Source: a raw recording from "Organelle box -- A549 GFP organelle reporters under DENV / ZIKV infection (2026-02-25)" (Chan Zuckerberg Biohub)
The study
Live A549 human lung adenocarcinoma cells, each well carrying one GFP-tagged organelle marker (EDC4, MAP1LC3B, NCLN, ATP1B3 or GOLGA2), were imaged in 3D every 6 h on a spinning-disk confocal in two uninfected wells, a Dengue virus well and a Zika virus well.

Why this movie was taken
It is one of 9 fields from the Dengue well (C1) of the EDC4 set, which also has 9 Zika fields and 18 uninfected fields; it was not chosen for what it shows. Left: GFP-tagged EDC4, a P-body marker, as a maximum projection that may not span the cells' whole depth (gamma 0.7; brightest parts can saturate). Right: label-free phase, one plane, same field. Scale 0.352 µm per pixel. There are three frames, at 0, 6 and 12 h after the first; later frames had no cells in focus and were cut. Filming began a few hours after virus was added; exact delay and dose are not given. No channel reports which cells are infected. Cells can move, divide or detach unseen between frames. Bleaching, drift and focus are uncorrected.

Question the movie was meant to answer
In a well given Dengue virus, do the EDC4-GFP signal and its distribution, and the cells' number and shape, change over time, and if so how?

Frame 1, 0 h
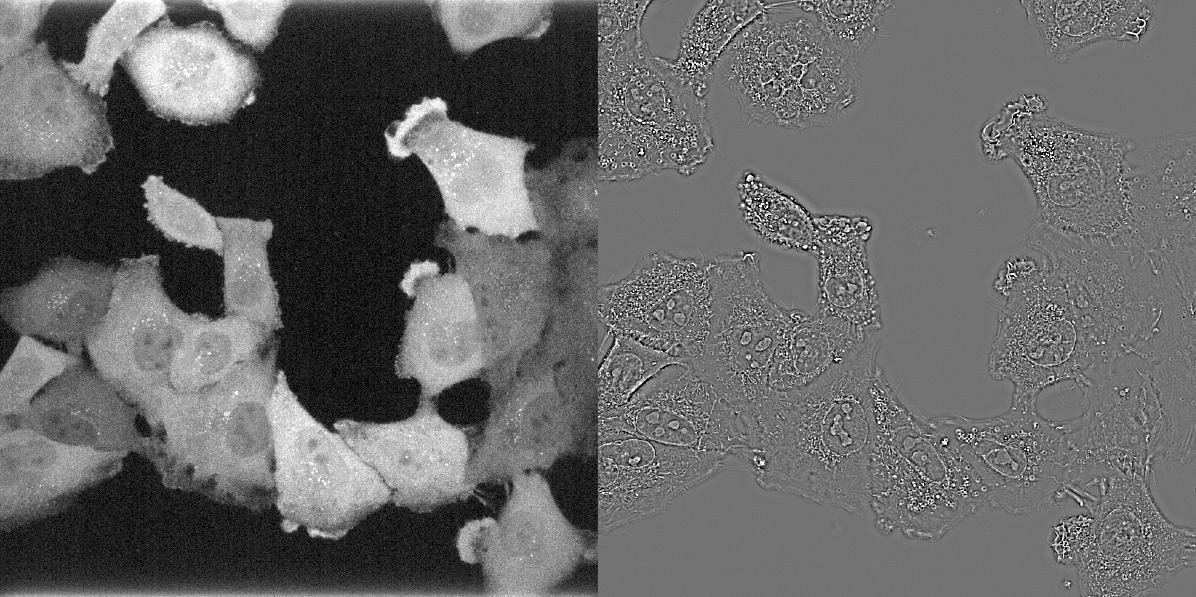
These A549 lung epithelial cells carry GFP on EDC4, the scaffold that links the decapping enzyme DCP2 to its activator DCP1A. EDC4 exchanges between a soluble pool and P-bodies, cytoplasmic RNA-protein condensates holding untranslated mRNA and decay factors. Dengue delivers a capped, positive-strand RNA that is translated and copied at ER membranes. In other work, flaviviral RNA stalls the exonuclease XRN1, and some flaviviruses reduce or repurpose P-bodies [PMC3939463], so the experiment asks whether EDC4 condensates, or the cells themselves, change.

A few hours after virus addition, most EDC4 is diffuse in the cytoplasm, with small puncta, probably P-bodies, scattered or clustered near nuclei. Many nuclei are somewhat dimmer, with darker nucleoli. Total signal varies widely between neighbours, probably reflecting expression and cell thickness, and cannot identify infection.

The cells form loose, subconfluent islands and mostly look healthy: spread, attached, with clear nuclei and nucleoli in phase. Several at free edges raise ruffles, folded membrane seen in phase and filled with GFP, suggesting active actin-driven protrusion; their brightness probably reflects stacked cytoplasm rather than P-bodies. One large, bright, rounder cell is probably multinucleated: several rounded compartments, some dimmer in EDC4 as nuclei are, surround a central cluster of puncta. Failed division or cell fusion could produce this, and nothing here links it to virus. Widespread cytopathic damage is not evident, but early infection could look just like this.

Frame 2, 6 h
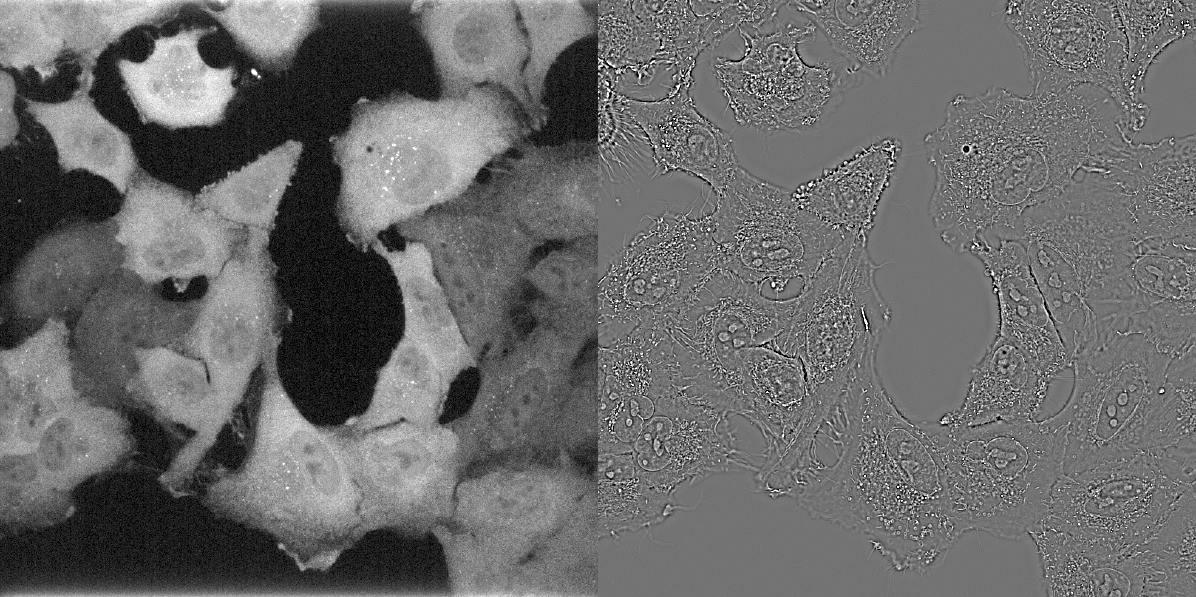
The A549 cells spent these 6 h spreading, rearranging and probably dividing, with no sign of widespread collapse. Covered area rises from about 57% to 70% of the field and the cells in view from roughly 23 to 30. At the left edge a cell only partly in view has rounded up and stands on radiating retraction fibres, probably for mitosis. Two nuclei, in what may be daughter cells, now lie beside the central gap, near where one ruffled cell had been. The large, folded ruffles are gone, and the upper ruffled cell, if it is the same one, has flattened into a broad sheet, so those ruffles were probably transient protrusions.

That cell keeps a bright EDC4 cluster beside its nucleus, so condensates, probably P-bodies, are still present there; 6 h sampling cannot show whether individual ones persisted. Elsewhere, puncta are sparse and variable over diffuse EDC4, and somewhat fewer stand out per covered area than before. Flattening, focus or bleaching could contribute, so this is not by itself evidence of condensate loss.

The probable multinucleated cell has pulled in, with concave edges suggesting retraction between adhesions. Its EDC4-dim nuclear lobes and central puncta remain. Infection, stress or ordinary motility could explain the retraction.

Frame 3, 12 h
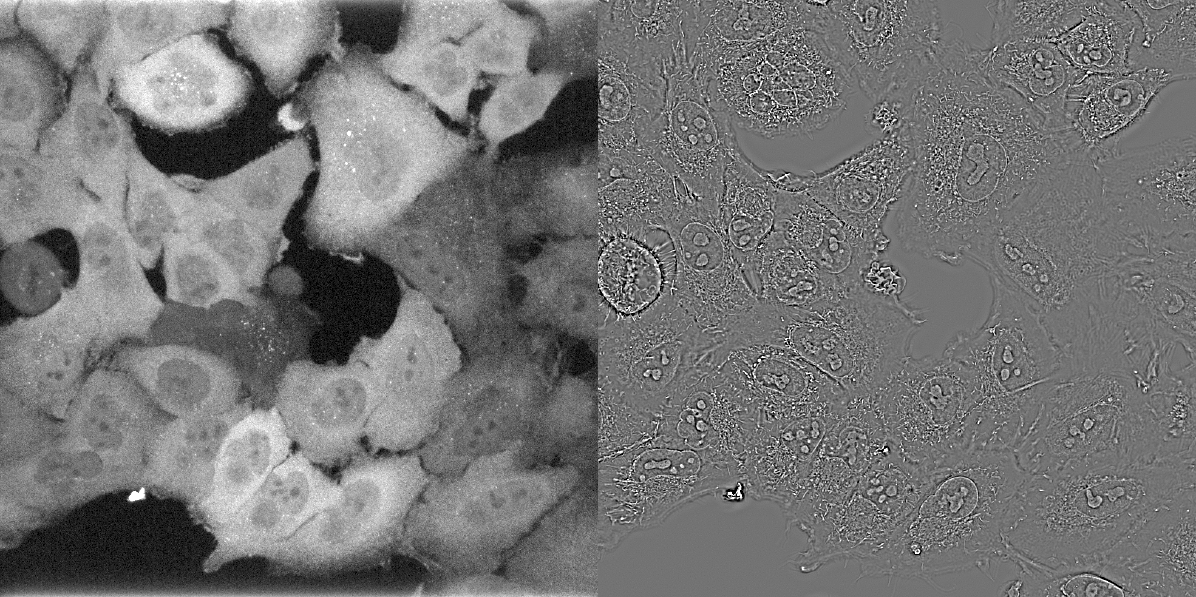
The A549 cells keep filling the field, now about 86% covered with roughly 39 cells in view. The central gap has narrowed, and compact cells sit in tight groups at the lower edge and upper right, probably from unseen divisions plus migration. At the left edge, a rounded cell with radiating retraction fibres has no clear nuclear outline and an EDC4-poor central band, as a metaphase plate seen edge-on would give. It is probably in mitosis, so at least part of this population is still cycling.

Two granular structures at free edges resemble the folded ruffles seen at 0 h in phase texture and GFP filling. The crescent beside the broad upper cell is probably a new ruffle; the round one beside the gap matches the adjoining dim cell in brightness and could be its folded edge or a shed fragment. A separate, very bright clump is probably debris. None shows viral cytopathic damage.

EDC4 condensates persist. The broad upper cell keeps its puncta, and a dim cell beside the gap holds a dense cluster, probably P-bodies, more conspicuous than the faint puncta of similarly dim cells at 6 h. The probable multinucleated cell has re-spread, and its rounded nuclei surround a central puncta cluster, so its retraction was reversible. Across the field, puncta per covered area are about half the 0 h value, because the cells expanded without a matching rise in detectable puncta. Crowding, focus or bleaching could cause that as well as infection.

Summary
EDC4 helps assemble the mRNA-decapping machinery and exchanges between a diffuse cytoplasmic pool and P-bodies, condensates holding untranslated mRNA and decay factors. Dengue RNA must be translated and copied in that cytoplasm, so infection could plausibly alter these condensates; in other work on A549 cells, Dengue moves the P-body exonuclease XRN1 to viral replication sites [PMC5309953].

At 0 h, A549 cells formed loose islands with mostly diffuse EDC4, puncta that are probably P-bodies, and large ruffles on several free edges. One large cell was probably multinucleated, with puncta gathered among its nuclei. By 6 h those ruffles were gone, cells had spread into the gaps, one edge cell had rounded up, probably for mitosis, and the multinucleated cell had partly retracted. By 12 h the cells covered most of the field, another rounded cell was probably in metaphase, a ruffle had probably formed again, and the retracted cell had re-spread. Puncta were present throughout, including a perinuclear cluster in one broad cell in all three frames, although 6 h sampling cannot show whether individual condensates lasted or were rebuilt.

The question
The movie answers this partly. Coverage rises from about 57% to 70% to 86%, and cells in view from roughly 23 to 30 to 39, probably through division, migration and spreading. Shapes shift from ruffled and loosely spaced to flatter and more closely packed, without widespread rounding or detachment. EDC4 remains mostly diffuse and does not relocate across the field. Detectable puncta per covered area fall by about half over 12 h. Two uninfected fields examined the same way show declines at least as large over the same 12 h, as well as similar filling, ruffling and mitotic rounding. The decline therefore gives no evidence of a Dengue effect; crowding, cell thickness, focus or bleaching could explain it. Infected cells are unidentified, few fields were compared, and filming ends perhaps before strong effects.

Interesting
1. A dim cell beside the gap at 12 h has a dense puncta cluster over little diffuse EDC4. Dim cells at 0 h also held clusters, while those at 6 h showed only faint puncta. Condensates may have regrown in this cell, through stress, infection or cell cycle (P-body number rises in S/G2 [PMC3534667]), or simply show with better contrast. Confidence is low. Test: measure condensed fraction against total GFP, with DDX6 and viral dsRNA or NS3 staining.

2. The probable metaphase cell at 12 h still shows a few small EDC4 spots. In other human cells P-bodies, including EDC4, disperse in mitosis [PMC3534667], so dispersal here may be incomplete, or the spots may not be P-bodies. Confidence is low. Test: film every few minutes in full 3D with a chromatin marker and a second P-body protein.

3. The probable multinucleated cell gathers its EDC4 puncta at the centre of its ring of nuclei in all three frames, even while it retracts and re-spreads. P-bodies interact with microtubules in other work [PMC3534667], so a shared microtubule hub may hold them there. Confidence is moderate for multinucleation, low for the mechanism. Test: stain DNA, pericentrin and microtubules, then depolymerise microtubules, alongside uninfected cells.

